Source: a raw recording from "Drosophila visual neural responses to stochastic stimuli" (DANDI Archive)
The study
The authors altered ion channel expression in single cell types of the fly's motion-detection circuit, to ask how the timing of excitatory and inhibitory inputs sets the speed tuning of the direction-selective T4 (light edges) and T5 (dark edges) neurons.

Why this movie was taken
It is one of many recordings, here a female genetic control by its label (CT1 driver, no manipulation). T4 and T5 in the optic lobe of a living fly express GCaMP6f (brighter when calcium rises), imaged by two-photon at 930 nm. Left: fluorescence. Right: dF/F against each pixel's 25th percentile in this clip, -100% black to +523.6% white, so no change is dark grey. The clip is the first 59.69 s of a longer session: 195 frames, each averaging 4 raw frames, about 0.31 s apart if the stated 13 Hz is right. The session included sine-wave gratings, but stimulus times are not stored. Stripes or uniform flicker are probably stray stimulus light. Motion correction can leave jumps and black margins; 71 raw frames were moved back. Scale not recorded; orientation uncertain. Not chosen for its content; may be uneventful.

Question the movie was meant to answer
How does T4 and T5 calcium behave over time in a control fly during a visual-stimulus session, and where in the field does it change, if at all?

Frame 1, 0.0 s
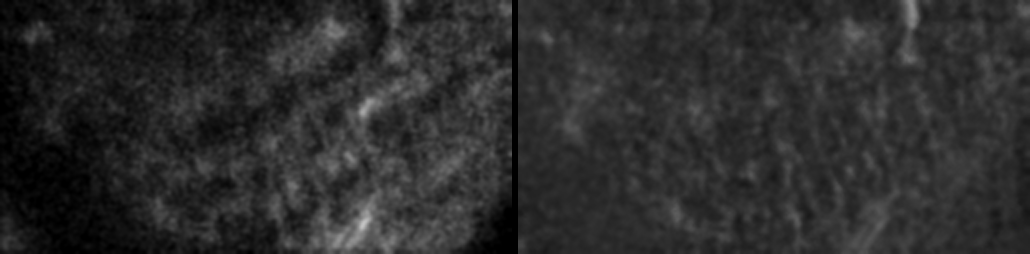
T4 and T5 neurons are the first strongly direction-selective cells in the fly's motion pathway. From other work, T4 dendrites in medulla layer 10 compare light-edge inputs from neighbouring columns and T5 dendrites in the lobula compare dark-edge inputs: excitation and inhibition arrive with different delays, so motion one way depolarises the cell and motion the other way is suppressed. Depolarisation opens voltage-gated calcium channels, and the axons carry the signal to four lobula plate layers, one per preferred direction. The session probes how input timing sets the preferred speed; this fly, with its ion channels unmanipulated, supplies the normal reference.

At the start most of the imaged neuropil sits near its resting calcium level. GCaMP6f is dim and grainy across a broad meshwork, probably densely packed T4/T5 neurites, with a few brighter strands and spots that mark thicker processes or more indicator as readily as activity. Three places already stand at roughly twice their own baseline: a thin process at one margin, a patch in the upper neuropil and a strand at the lower edge. They are either locally active neurites or bright structures shifted by brain movement, which one frame cannot separate. No layer-wide response is visible, so nothing here shows a grating driving the population.

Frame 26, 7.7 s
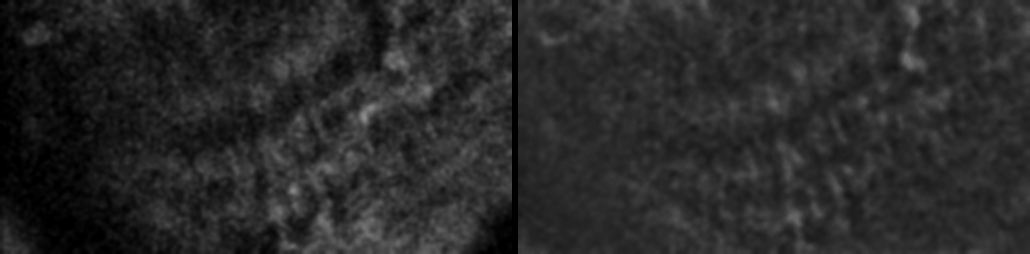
The T4/T5 population settles to resting calcium after a small response at the very start. The patch in the upper neuropil and the strand at the lower edge brighten together at 0.3 s, then fade within about a second, while the bent, brighter process in the middle keeps its shape and brightness. The fine strands around them keep their pattern, so the imaging plane barely changed and falling calcium explains the fade better than lost focus. Perhaps the neurites are recovering from a stimulus as the recording opens. For the next six seconds no layer-wide rise suggests a grating driving many cells together.

The thin process at the margin remains above baseline throughout. That weakens the idea of a brief calcium transient, because GCaMP6f would normally fall within a second or so after one. Displacement relative to its usual position, or sustained calcium, fits better. Fine parallel dF/F streaks follow the regularly spaced strands, probably column-by-column neurites. Their persistence also suggests misalignment with the clip's baseline rather than synchronous firing of neighbouring columns.

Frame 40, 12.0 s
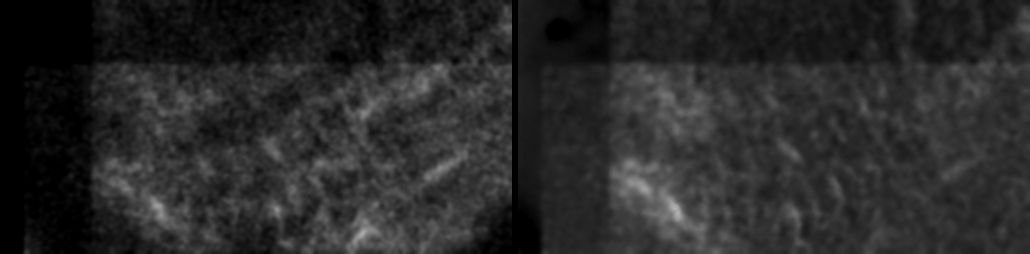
T4/T5 processes now become active in two bouts, the clip's first strong calcium signals. From 8.9 s a small site at the outer end of the bent process flares to more than five times its baseline by 9.2–9.5 s and has faded by 11.4 s. Straight strands near the lower edge brighten from 9.2 s and stay raised; a spot in the middle neuropil peaks at 10.5 s and is gone by 11.4 s; the far end of the upper band brightens from 10.5 s and is still raised at 11.7 s. The column-like strands stay in place, so movement explains these staggered peaks poorly. Most other flies in this dataset also become active between 8 and 11 s, so the drive is probably visual.

The second bout begins at 11.7 s, when the outer, lower end of the slanted band and a patch in the middle neuropil light up. The brain lurches only at 12.0 s, when that outer band is brighter still beside the missing margin. Because it lit up before the lurch, calcium entry explains it better than displaced tissue.

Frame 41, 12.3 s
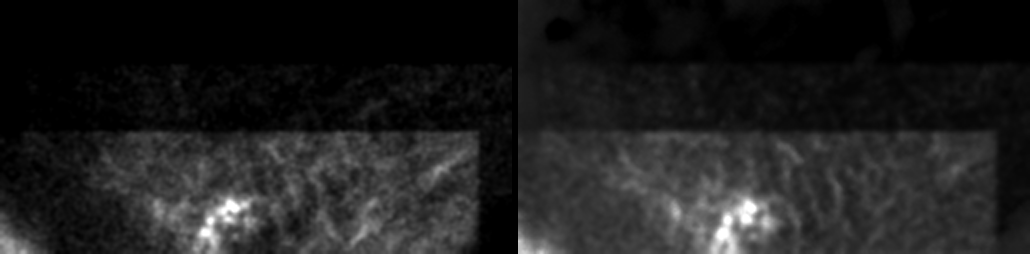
The T4/T5 response is moving inward along the slanted band, toward the bent process. Within one 0.31 s step the outermost neurites of 12.0 s dim to a weaker strand, and beside them, nearer the bent process, a tight cluster of rounded, very bright spots fills with calcium. The swellings are probably axon terminals or bunched branches. A patch at the lower corner brightens too.

The brain is still moving, so a small change in depth may alter their brightness. But the slanted process and the fine column-like strands hold their places and pattern, so much the same tissue is in view. Other flies in this dataset, including ones with almost no brain movement, light up in the same part of the neuropil at the same moment and in the same order. A shared schedule points to the visual stimulus, probably an edge or bar exciting neighbouring columns in turn; its time and shape are not recorded here.

The near-black dF/F along the widened margins is missing data, not falling calcium.

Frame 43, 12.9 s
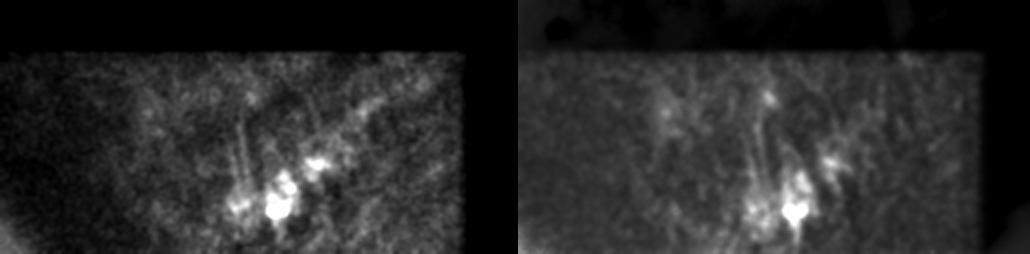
A patch of activity is passing from one group of T4/T5 neurites to the next, along the slanted band toward the bent process. The first cluster swells and merges at 12.6 s, then dims by 12.9 s. Its neighbour brightens at 12.6 s and is the strongest site by 12.9 s, when a third site lights up farther along the same band. A fine strand above them keeps roughly its place, so a simple sideways shift does not explain the handover.

Neighbouring columns view neighbouring points in space, so a moving edge would recruit them in this order, and other flies show the same order at the same moment. The dimming within 0.3 s is fast, but it is within reach of GCaMP6f, whose own off time is about 0.2 s (PMC5472182). The brain is still shifting, so movement in depth may add to the changes in brightness.

Two thin, parallel neurites rise from the first cluster, one toward a small active spot. They show longer by 12.9 s, through calcium spreading along them or a focus change.

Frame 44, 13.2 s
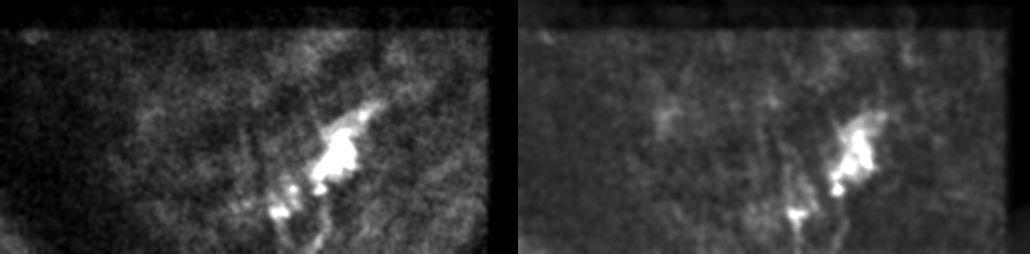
Activity has moved on to a third group of T4/T5 neurites, extending the sequence seen at 12.9 s. The site that was just lighting up is now the strongest, a cluster of several rounded, very bright lobes with a weaker tail reaching farther along the slanted band. The second site has dimmed but keeps its forked outline in the same place, and the first cluster is nearly back to the surrounding level. Because the second site fades without moving, falling calcium explains it better than sideways displacement.

The two thin neurites from the first cluster and the small spot above them fade with it, as expected if they belong to the same cells. Fine processes also run away below the second and third sites, probably their connecting neurites.

A moving edge or bar crossing neighbouring columns would produce this one-way order. The brain has shifted again, but other flies give the same order at this moment with much steadier brains, so a tilted focal plane sweeping through the band is now an unlikely cause.

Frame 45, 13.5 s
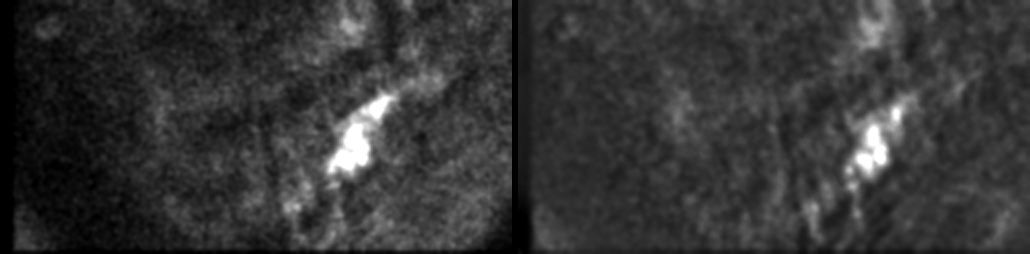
Calcium activity is still advancing along the slanted band of T4/T5 neurites, and the sequence seen since 11.7 s now shows within a single group. The three large lobes of the third site keep their shapes and arrangement, so the same structures are being followed even though the brain has jumped again. Behind them, the two small beads dim sharply, and the forked second site falls close to the surrounding level. Ahead of them, a spot that was only faint at 13.2 s brightens. Fading at the rear and rising at the front fits neighbouring columns being driven in turn, probably by a moving edge: the front has advanced much farther than the leftover image shift, and other flies show the same advance.

A separate patch in the upper neuropil also stands out more. It lay partly against the missing margin a moment ago, so tissue returning to view could explain it as well as new calcium.

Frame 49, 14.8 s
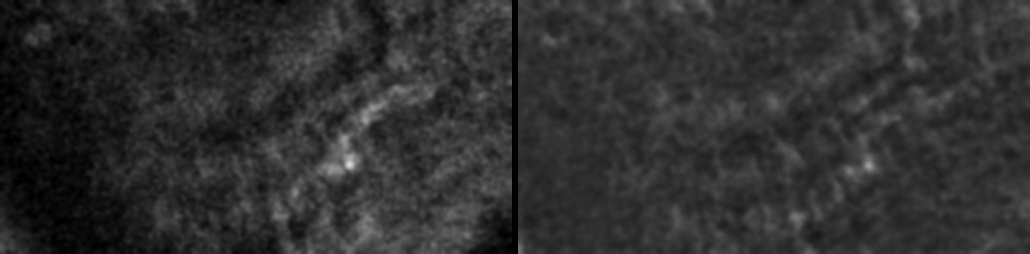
The active T4/T5 neurites are returning toward rest, and the sequence along the slanted band stops here. The third site loses much of its signal by 13.8 s, then fades more slowly. Its merged lobes resolve into a bent process with a few beads, probably the same process seen early in the clip. The spot ahead dims too, and no further group lights up, so the moving edge had probably left the region or stopped driving these cells.

The first drop coincides with another brain shift, so focus may contribute. But the fade then continues in place while the tissue is fairly steady, which fits voltage-gated channels closing and pumps and buffers clearing calcium. One bead stays brightest, through slower clearance or more indicator.

The upper patch also fades while fully in view, so tissue returning from the margin was not the whole explanation at 13.5 s.

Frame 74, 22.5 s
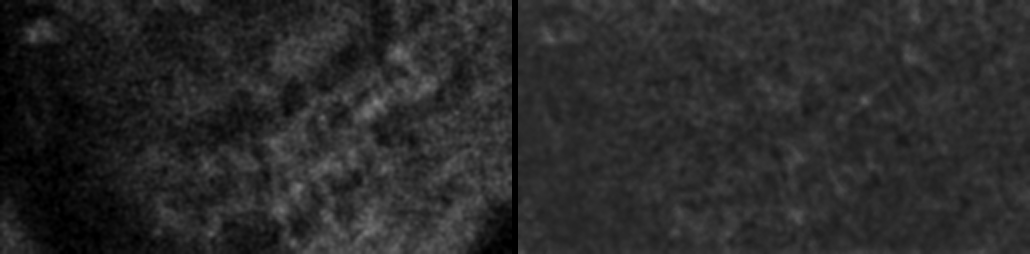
The T4/T5 neurites finish returning to rest and then stay quiet for about six seconds. The brightest bead of the third site is already much weaker by 16.0 s and sinks into the surrounding texture, without any new group lighting up. This refines my 14.8 s note: extra indicator alone would have kept the bead bright at rest, so slower calcium clearance, or a small focus change, explains it better. The short middle segment of the bent process does stay visible while its dF/F is near zero, as expected of a thicker or indicator-rich stretch at resting calcium.

The column-like strands and a thin upper process come and go weakly in dF/F together, which suggests small brain movements rather than firing.

From other work, T4/T5 respond little without motion in their preferred direction. This quiet could therefore reflect a pause between stimuli or a pattern these cells ignore; without stimulus times, neither can be chosen.

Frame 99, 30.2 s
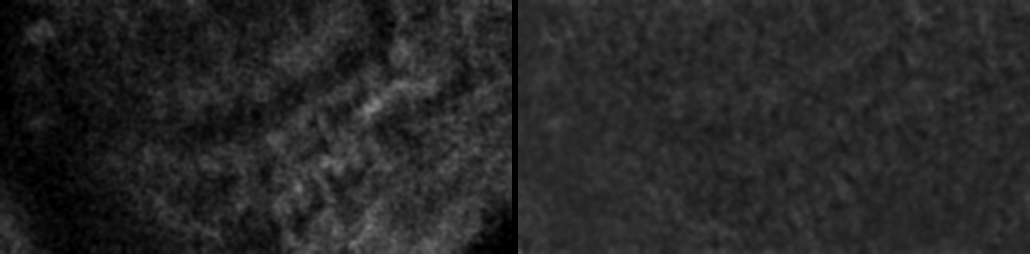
A second wave of calcium runs inward along the slanted band of T4/T5 neurites, then the population returns to rest. After a faint rise at 24.0 s, a patch at the outer, lower end glows at 24.3 s. The activity broadens inward at 24.6 s, a tight cluster of very bright lobes farther along leads at 24.9 s, and by 25.2–25.5 s the signal has reached the bent process. The whole band dims in place from 25.8 s and only a trace remains at 26.5 s, as expected of pumps and buffers clearing calcium.

The first steps come while the tissue is steady and in its usual plane; the brain lurches only at 24.9 s. Depth movement therefore cannot have started the wave, and the lurch may be the fly reacting to what it sees. The order matches that at 12–13.5 s, and other flies respond at the same time in the same sense, so a moving edge exciting neighbouring columns is the likely cause. The peak is weaker and covers less of the neuropil than before.

At 28.9 s the bent process brightens modestly and fades by 29.5 s: perhaps a small separate response. The thin process above it brightens too, so a focus change remains possible.

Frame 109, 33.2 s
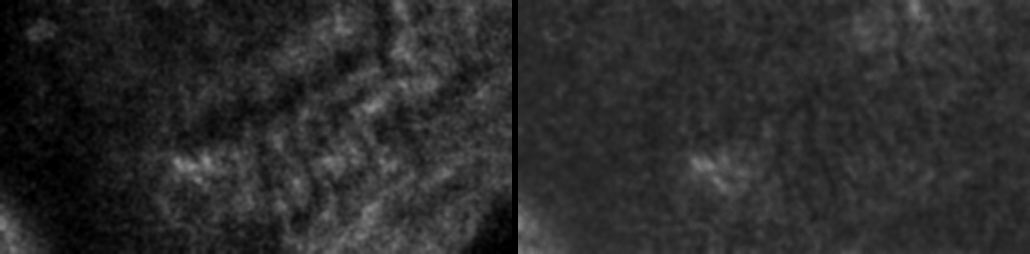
T4/T5 neurites break about two and a half seconds of rest with what is probably a new local burst of calcium entry, in a group not clearly active before. Until 32.6 s the neuropil stays near baseline, with only weak flicker in its fine texture. By 33.2 s, a forked cluster has brightened at the outer end of the lower meshwork, with a diffuse glow around it, as if several fine branches had filled with calcium.

The bent process and the isolated spot in the dim tissue nearly keep their places, so a large sideways lurch is not needed here, unlike at 12 and 24.9 s. Some strands do change texture, so a small focus change remains possible.

A patch in the upper neuropil and a broad glow at the lower corner also rise. A shared visual input could recruit separate groups together, but the corner glow may be tissue moving into focus. Whether the forked cluster fades in place will be the better test.

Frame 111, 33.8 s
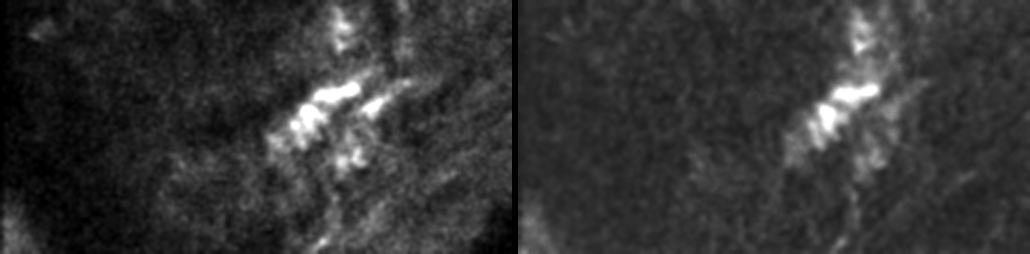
The T4/T5 neurites now give one of the clip's strongest and most widespread responses, probably real calcium entry passing between neighbouring groups. By 33.5 s the upper patch, the inner end of the slanted band and the bent process flare together. By 33.8 s the upper patch has weakened slightly, while activity has spread along the band toward the forked cluster, filling a row of thick, very bright lobes. The bent process stays in place, so a sideways lurch explains little; the isolated outer spot smears at 33.8 s, so some movement contributes.

The forked cluster fades where it stood, passing the test set at 33.2 s, though a focus change could also dim it. A moving edge recruiting neighbouring columns would fit this spread, without proving it.

Spots beneath the bent process, and a thin neurite running from them to the lower edge, also brighten by 33.8 s. These may be connecting neurites or another layer driven by the same input.

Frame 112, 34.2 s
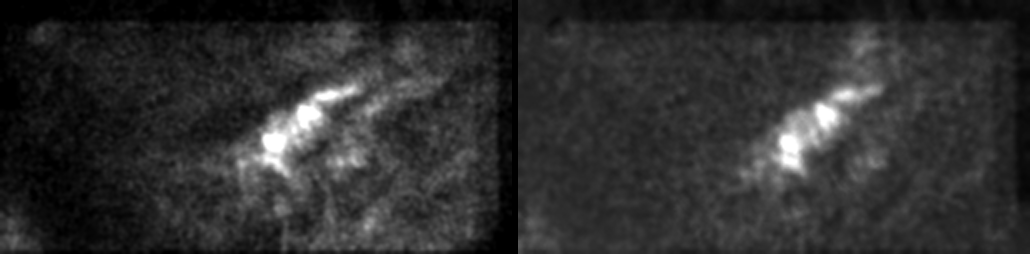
Calcium activity is still travelling outward along the slanted band of T4/T5 neurites, now as a clearer handover. The inner lobes that dominated at 33.8 s dim in place and the middle lobe stays near its peak. A faint glow at the outer end becomes a very bright, two-part cluster within about 0.3 s. Because these sites keep their shapes and spacing, sideways displacement does not explain the sequence. An edge moving across neighbouring columns, exciting each group in turn, probably does.

These lobes form their own row, parallel to the row that carried the inward waves at 12 and 24 s and just above it. Two neighbouring strips with opposite directions are what adjacent lobula plate layers would give: layer 1 prefers front-to-back motion and layer 2 back-to-front, with upward and downward in layers 3 and 4 (PMC5582866). So this is probably a different set of axon terminals, answering motion the other way.

The upper patch, bent process and spots beneath it also dim quickly. The widened margins show that the brain has shifted again, so lost focus may add to falling calcium there; a simple overall loss of focus would not brighten the outer cluster.

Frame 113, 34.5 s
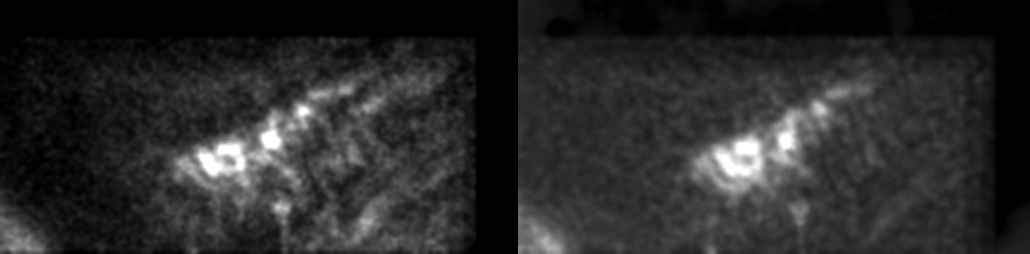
The calcium activity moves another step outward along the slanted band, reaching T4/T5 neurites that were near rest 0.3 s earlier. The two-part cluster that had just lit up shrinks to one bright spot with a weak fork below it. The middle lobe dims beside it, while a larger ring-shaped group beyond them becomes the strongest site. The older sites nearly keep their places, so the ring is newly bright rather than the previous cluster displaced. Its dim centre may be an unlabelled or inactive profile enclosed by active neurites.

An edge driving neighbouring columns in turn remains the best explanation. The brain has jumped again and the rear sites dim within about 0.3 s, close to the limit of GCaMP6f, so a change in depth may add to the dimming. But other flies show the same outward order at this moment with little or no brain movement, so a focal plane sweeping outward is an unlikely source of the sequence.

The stalked neurite below the band and the glow at the lower corner also strengthen, through calcium entry or a small change in focus.

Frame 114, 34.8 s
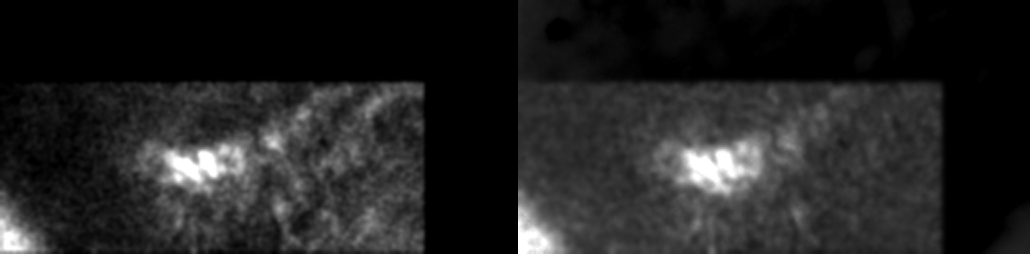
Calcium activity is still stepping outward along the slanted band, now within the ring-shaped group of T4/T5 neurites. The ring's inner half dims to a faint outline with small beads in the same place, its outer lobe stays very bright, and a flanking lobe beyond it, only weakly active 0.3 s ago, becomes just as bright. The middle lobe behind falls close to the surrounding level. Because these outlines hold position, the handover is not sideways displacement. Neighbouring columns excited in turn by a moving edge would give this order.

The correction for brain movement has grown while the sequence advanced, but the fine mesh of resting strands below the band still shows its usual pattern, so much the same tissue is in view. The same outward advance occurs in steadier brains of other flies at this time. The lurch therefore accompanies the response rather than creating it; the fly may be reacting to the stimulus.

The corner patch brightens strongly behind nearly the same slanted boundary. Most other flies brighten there at about this moment too, so calcium entry is likely, with some contribution from movement possible.

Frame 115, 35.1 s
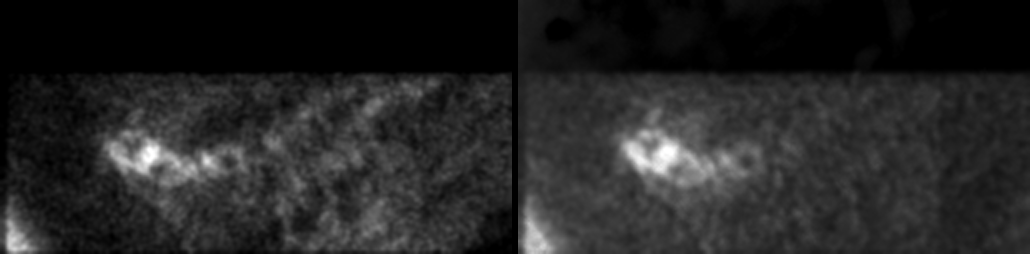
Calcium activity takes another step outward along the slanted band, into T4/T5 neurites that showed only a faint outline 0.3 s ago. That outline is now the strongest site, with two bright arms around a dim centre and a weaker process above. The two very bright lobes behind it fall to a moderate glow, and the ring-shaped group keeps its dark centre in nearly the same place while its beads fade. The peak is lower than before, so the response may be weakening as it travels.

The brain has jumped again, and the sideways correction has largely reversed while the sequence kept its direction. That is hard to explain by a steadily drifting, tilted focal plane, although depth need not follow sideways movement. A moving edge exciting neighbouring columns in turn is the better explanation, supported by the same step at the same time in other flies.

The corner patch shrinks and dims a little, partly because tissue is lost at the new margin, so the fall in calcium there cannot be measured exactly.

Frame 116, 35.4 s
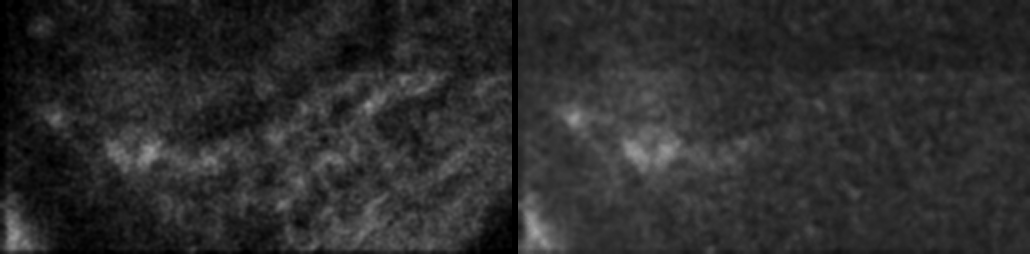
Calcium is falling in the T4/T5 neurites that led the sequence at 35.1 s, while a weaker signal appears one step farther out. The two bright arms lose about half their dF/F but keep their shape and spacing, and the ring-shaped group behind them drops almost to the surrounding level. Beyond the arms, a small spot rises to about three and a half times its baseline in tissue that was near rest, joined to them by a faint slanted trail. An edge still crossing neighbouring columns could recruit it, but this response is small, so the drive is probably ending or reaching few labelled neurites in this plane.

The brain has also snapped back: the missing margin refills, and the fine strands sharpen with dF/F near zero, as expected of resting structures back at their usual depth. A change in depth could therefore speed the dimming or reveal the new spot. The corner patch is fading too, a little more slowly than the arms, which suits calcium clearing there after the same stimulus.

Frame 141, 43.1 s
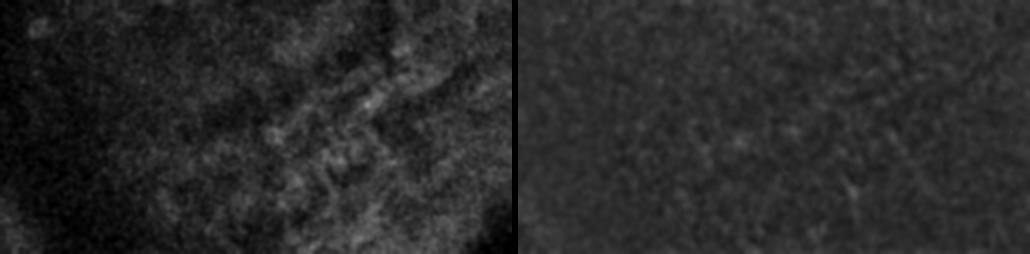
The T4/T5 neurites that carried the outward sequence are back at rest by 36.6 s, and the population stays quiet for at least six seconds. The two bright arms and the small spot beyond them lose nearly all their dF/F within 1.2 s, as calcium is pumped out and buffered and GCaMP6f follows. The corner patch falls over the same period, and no further group lights up.

At rest the arms almost vanish into dim neuropil, while the bent process stays visible at near-zero dF/F. The fine strands keep their pattern with only a slight sideways drift, so the plane is nearly the same as before the sequence. The outer neurites therefore probably hold little bright indicator at resting calcium and show only when they are active.

A thin, forked process in the lower meshwork stays weakly above baseline from about 38 s. The tissue has settled slightly away from its earlier position, so misalignment with the baseline explains this better than sustained calcium.

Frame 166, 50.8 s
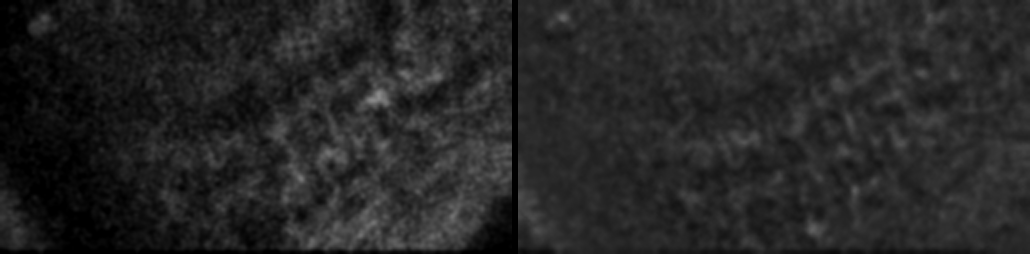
The T4/T5 population answers with a second outward wave, weaker than the one at 33–35 s, and is otherwise near rest. At 45.5 s a short stretch of neurite just above the bent process rises above baseline. The signal broadens there at 45.8 s, spreads with the upper neuropil to the inner part of the slanted band at 46.2 s, moves to the middle of the band and its column-like strands at 46.5 s, and reaches the outer part at 46.8 s, largely gone by 47.4 s. Each place leads for about 0.3 s, so this is a travelling response rather than a layer firing together.

The brain does not lurch, and the fine strands keep their pattern throughout, so a focus change is an unlikely cause. Other flies show the same outward wave at this time. It uses the upper of the two parallel rows, as at 33–35 s, so terminals with the same preferred direction were probably driven again. A patch at the far lower corner also flares briefly at 46.2 s.

From then on, bead-like dF/F texture persists across the meshwork as a margin opens below, which fits slight displacement better than sustained firing. The forked process has stayed raised for over ten seconds, far too long for one GCaMP6f transient; displacement explains it best.

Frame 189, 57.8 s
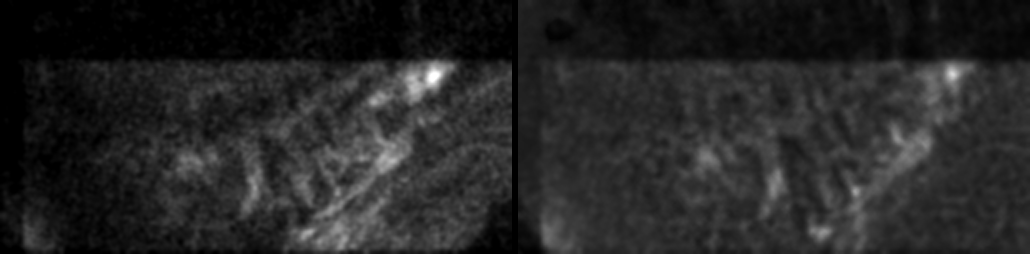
The T4/T5 population stays near rest until about 57 s, apart from one isolated response. From about 52.3 s a small spot brightens in the dim tissue beside the main neuropil, peaks at 53.2–53.5 s, and is gone by about 55 s. Its surroundings hold steady at first and the time course suits GCaMP6f, so a brief burst of calcium entry in one neurite is likely.

At 56.6 s dF/F turns into paired light and dark lines across the meshwork while the neurites themselves barely brighten. The strand pattern is intact but displaced, so this is movement, not synchronous firing.

A new response then starts before the brain lurches. At 57.2–57.5 s column-like neurites in the meshwork brighten, together with a cluster at the outer end of what is probably the bent process, close to where calcium rose at 9.2 s. By 57.8 s, when the brain lurches, the cluster is very bright and a thick neurite and a long, straight bundle stand out below. The lurch has altered the texture, so some outlines may come from a different depth. The earlier start, and activity in other flies at about 57–58 s, favour a visual response.

